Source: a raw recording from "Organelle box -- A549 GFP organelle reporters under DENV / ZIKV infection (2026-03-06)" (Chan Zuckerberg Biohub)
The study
Live A549 human lung adenocarcinoma cells, each well carrying one GFP-tagged organelle marker (MAP4, TOMM70, VPS35, ATG101, ATP1B3 or PEX3), were imaged in 3D every 6 hours on a spinning-disk confocal. The conditions were two uninfected wells, one dengue-infected and one Zika-infected.

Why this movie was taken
It is one of 9 fields from the dengue well (C1) with the MAP4 marker; fields of one well may overlap and are not independent replicates. Left: GFP-tagged MAP4, a marker for microtubules, as a maximum projection that may not span the whole cell depth, shown with gamma 0.7 and fixed contrast; the brightest parts can saturate. Right: label-free phase of the same field, one plane, reconstructed from brightfield. No channel reports which cells are infected. There are only 4 frames, at 0, 6, 12 and 18 h after the first; filming began a few hours after virus was added, and the dose is not given. Scale is 0.353 µm per pixel. Cells can move, divide or detach unseen between frames. Bleaching, drift and focus are not corrected.

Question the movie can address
Over 18 h in a well given dengue virus, do the MAP4 signal, cell shape or cell number change, and how does this compare with the uninfected and Zika wells?

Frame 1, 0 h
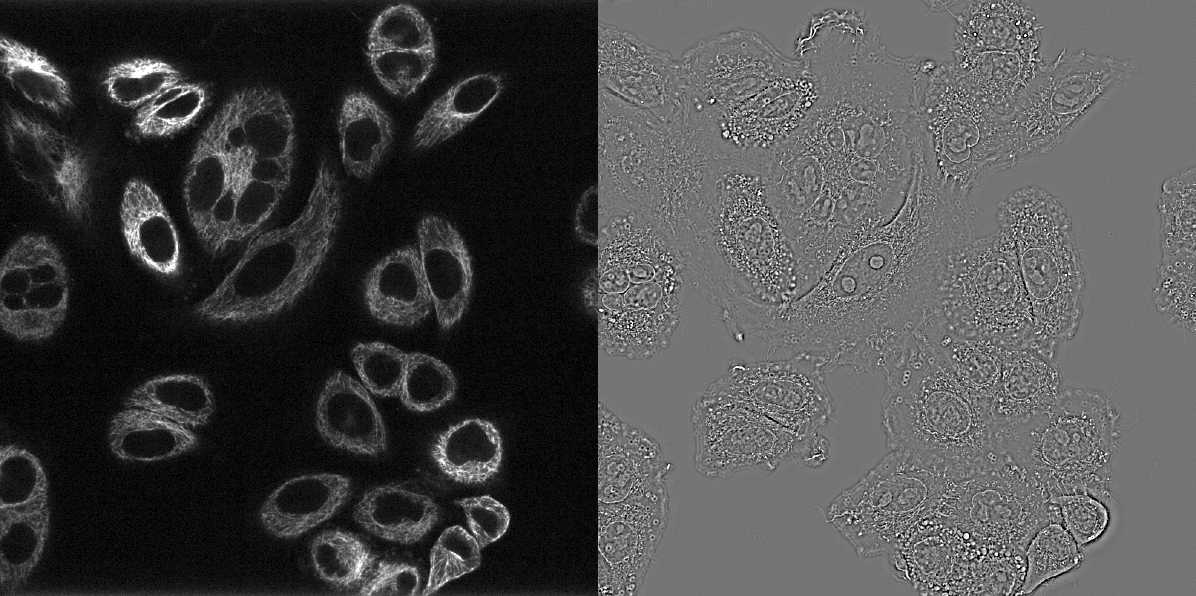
These A549 lung carcinoma cells are still in an interphase-like, adherent state, each with an intact microtubule array. MAP4 binds along microtubules and stabilises them, so GFP-MAP4 outlines the tracks on which kinesin and dynein move endosomes, ER and Golgi carriers. Dengue enters through endosomes and, in other work, replicates on remodelled ER membranes gathered near the nucleus. The experiment asks whether this disturbs the array, cell shape or survival.

In most cells MAP4 filaments wrap nuclei that exclude the marker, and no mitotic spindle is evident. Phase shows thin lamellae spreading well beyond the MAP4 signal, probably in part because the projection misses the lowest part of the cell. MAP4 intensity differs between neighbours, which may reflect expression level or cell thickness.

One giant cell holds several nuclei of unequal size around a dense MAP4 focus, perhaps clustered centrosomes; another near the field's edge looks similar. Failed division or fusion could produce this, and its presence only hours after virus addition makes a dengue cause doubtful. Two small, phase-bright-edged neighbours may be recent daughters or weakly attached cells. Nothing here identifies infected cells, so this is an early reference state rather than an uninfected baseline.

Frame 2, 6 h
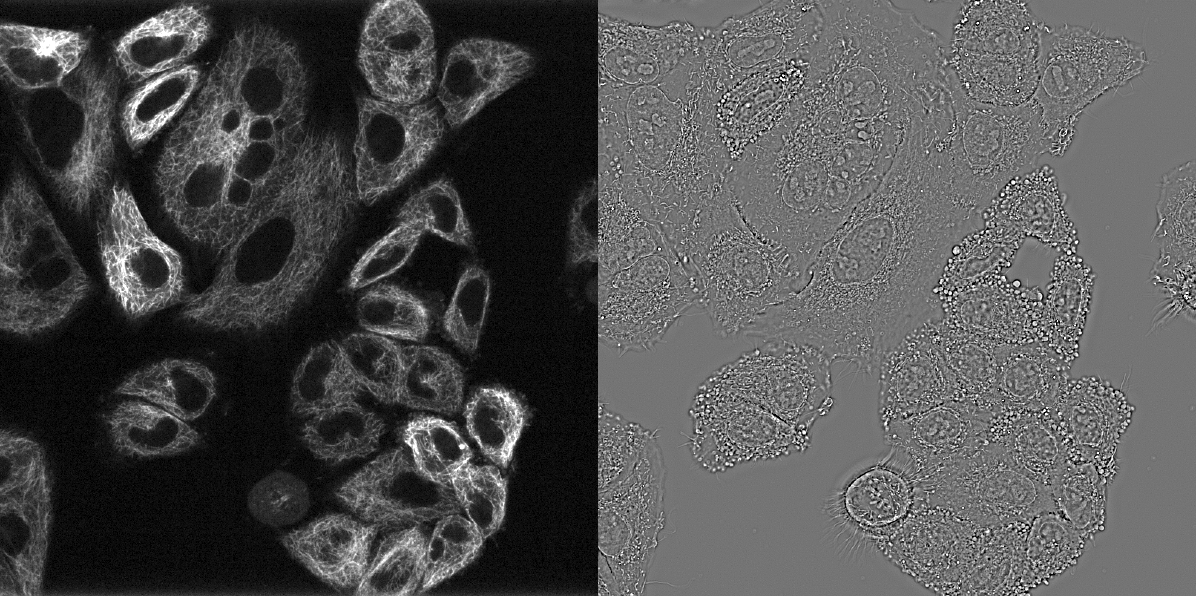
The population is still proliferating and keeping its microtubules intact. The two cells on the right are replaced by four around a cell-free gap, most simply explained if both divided. The lower cluster also gains cells, though the 6 h spacing leaves lineages uncertain. One rounded cell, held by retraction fibres in phase, has diffuse MAP4 across its whole body with a small filamentous focus, and short rods radiate from its centre in phase, probably condensed chromosomes. It is probably in early mitosis: the interphase array is dismantled for a spindle, and in other work mitotic phosphorylation loosens MAP4's grip on microtubules. A second cell, cut by the field's right edge, also has retraction fibres and weak, diffuse MAP4.

The giant multinucleate cell survives, its nuclei rearranged around a looser MAP4 focus. MAP4 filaments now reach farther outward in it and its large neighbour, but phase showed thin cytoplasm there already at 0 h, so spreading need not explain this. MAP4's reach grows in three uninfected fields over the same interval too, so a shared cause such as culture growth or a lower projected depth is likely. The two small bright-edged cells have apparently spread into the cluster, favouring recent daughters.

No widespread rounding or array collapse suggests dengue damage so far; infection status remains unknown.

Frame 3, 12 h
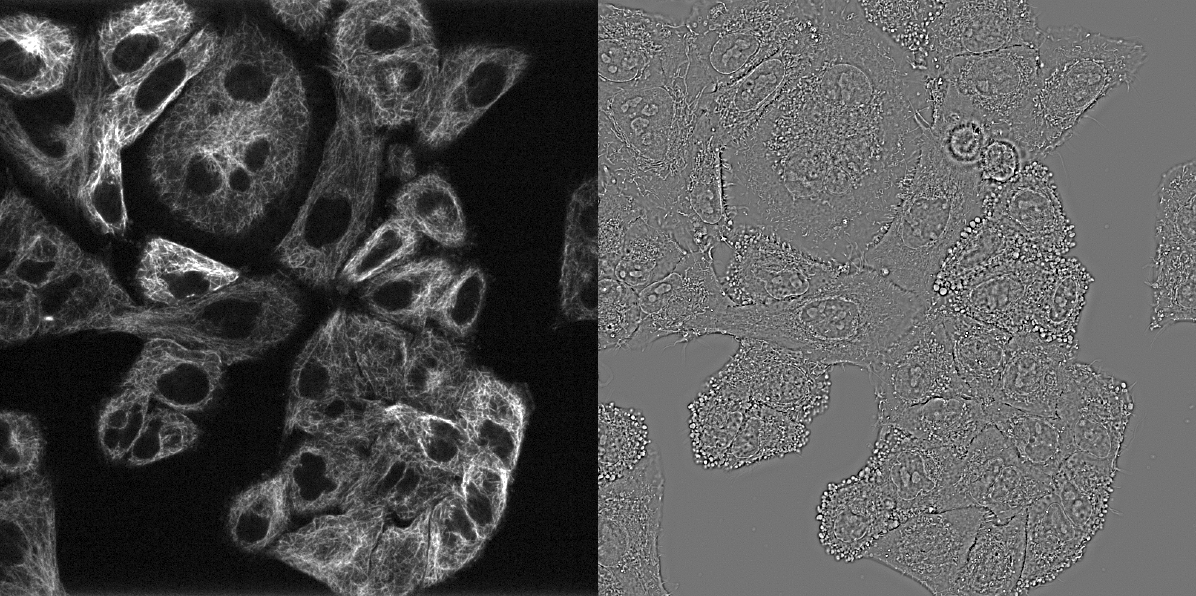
The cells keep dividing, migrating and closing gaps, with filamentous MAP4 arrays almost everywhere, so the system still looks like a growing culture. The rounded cell is gone and two spread cells occupy its area, one with a lobed nucleus. This fits completed mitosis, though migration or detachment is possible. Where one large cell bordered the giant cell, two similarly dim cells now lie, with MAP4 bundles along their long axes. They may be daughters, or one may have moved in. The isolated pair has become three cells, probably because its lower cell divided; the two new neighbours have unevenly lobed MAP4-free areas, with filaments curving over or into them.

The four-cell group, already touching the lower cluster at 6 h, has closed its central gap, probably through growth and crawling. The giant multinucleate cell persists; its MAP4 array is more rounded, but phase shows thin cytoplasm beyond it, arguing against whole-cell retraction.

Two small, touching round cells in phase, one with a fine MAP4 network and the other almost none, lie where a single large spread cell sat at 6 h. They are probably its daughters leaving mitosis, though dying cells cannot be excluded from one frame. These isolated changes do not establish a dengue effect.

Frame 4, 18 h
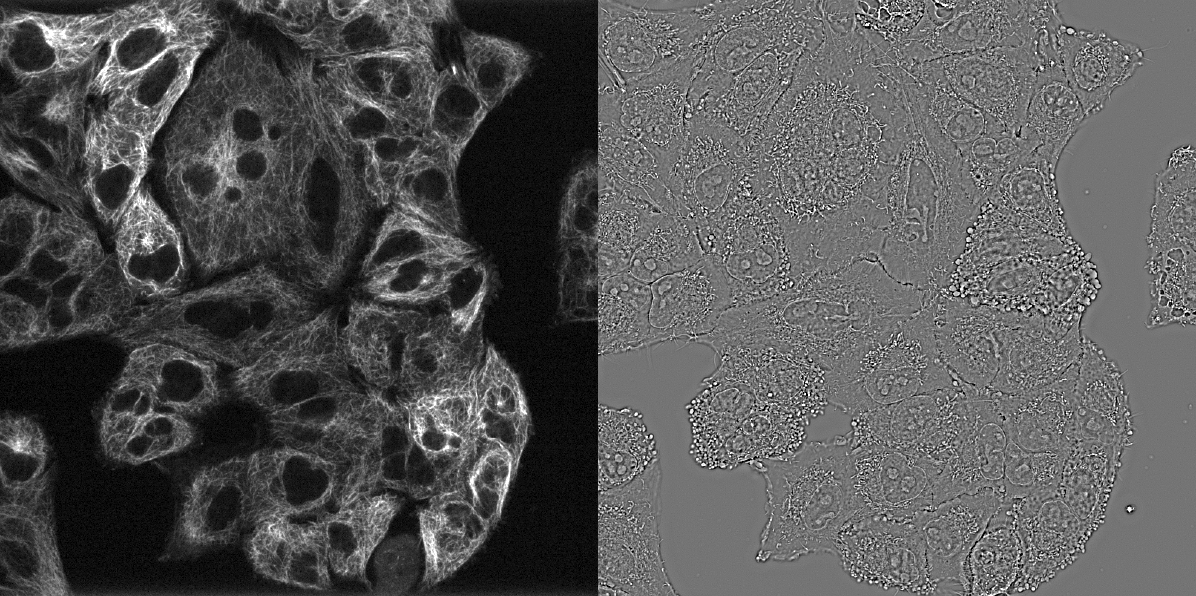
The culture keeps growing and closing gaps, with no spreading collapse of its microtubules. Where the two small round cells sat at 12 h, two flattened cells with small nuclei now lie side by side, one nucleus bilobed, favouring new daughters over dying cells. At the lower edge another cell has rounded, its MAP4 diffuse rather than filamentous, so it is probably entering or in mitosis, although no spindle is resolved. The lower cluster sends a broad lamella into free space.

The new change is vacuolation. Cells cut by the top and right edges now hold clusters of clear, rim-bounded compartments several micrometres across, which were not evident in these places at 12 h, and MAP4 filaments bend around them. Their microtubules persist, so the compartments displace the array rather than destroy it. They could be swollen ER or endosomes; in other work Zika virus causes vacuolation with ER dilation (PMC7508361), but ordinary cell stress could do the same.

The giant cell now shows MAP4 filaments almost to its borders, and its nuclei, some very small, surround a looser focus. Microtubules may have grown into the thin cytoplasm seen earlier, but a lower projected depth would look similar.

Most of this field gives no clear sign of dengue damage. The few vacuolated cells are a possible early effect, though nothing here shows that they are infected.

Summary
GFP-MAP4 marks the microtubules that organise and transport organelles in these A549 cells. Dengue virus uses this cell architecture for entry and, in other work, replicates on ER membranes.

At 0 h, the adherent cells hold filamentous MAP4 arrays around their nuclei, while phase shows thin lamellae beyond them. By 6 h, MAP4 reaches farther out, as in uninfected fields, and cell groups have gained members. One rounded cell has diffuse MAP4 with a small focus and rods like condensed chromosomes, so it is probably mitotic; a second at the field's edge may be. By 12 h spread cells occupy the first one's area, an isolated pair has become three, and two small round cells replace a large one. At 18 h these are two flattened neighbours, probably daughters, and another cell has rounded. A few edge cells then contain large clear vacuoles. The culture ends more numerous and more connected, and a giant multinucleate cell persists throughout. The 6 h interval makes individual lineages inferences.

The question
This movie answers the question partly. MAP4 stays filamentous in most cells. Visible cells rise from about 30 to about 50 by eye, counting those cut by the edge, and cell cover in phase rises from about two thirds to four fifths of the field. The area showing MAP4 doubles, from about 32% to 69%, but three uninfected fields show similar rises, to 1.7 to 2.4 times their starting area, so this is not a dengue signature. Typical MAP4 brightness within that area does not fall and little of the signal saturates; focus and depth remain uncontrolled. Rounding is isolated and fits division better than death.

The clearest candidate effect is late vacuolation in a few cells. A second dengue field also has vacuolated cells at 18 h, and one Zika field has far larger vacuoles with little growth in MAP4 area; I saw no comparable ones in the three uninfected fields at 18 h. That pattern suggests a mild virus effect, but it rests on few fields from single infected wells, and no channel identifies infected cells. In other work, A549 cells all infected with dengue looked much like mock cells at 28 h (PMC3966871), so the healthy look of most cells does not mean that they are uninfected.

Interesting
1. The giant cell keeps several unequal nuclei around a MAP4 focus for 18 h. It may be polyploid with clustered centrosomes, from failed division or fusion. Multinucleation is fairly certain, its origin is not. DNA, pericentrin and membrane labels, with filming from before infection, would test this.

2. Clear vacuoles appear between 12 and 18 h in cells at the top and right edges, and MAP4 filaments bend around them. They may be dilated ER, as described for Zika in muscle cells (PMC7508361), or swollen endosomes or stress. Their presence is clear, their link to infection is uncertain. ER and endosome markers with dengue NS3 or dsRNA staining, counted blind in all wells, would test it.

3. Phase-bright granules crowd some small and cluster-edge cells, while flat cells have fewer. Uninfected fields show similar granules, so they are probably a feature of the cell's state rather than of infection. They could be lipid droplets, vesicles or surface blebs; BODIPY and a membrane dye would distinguish these.

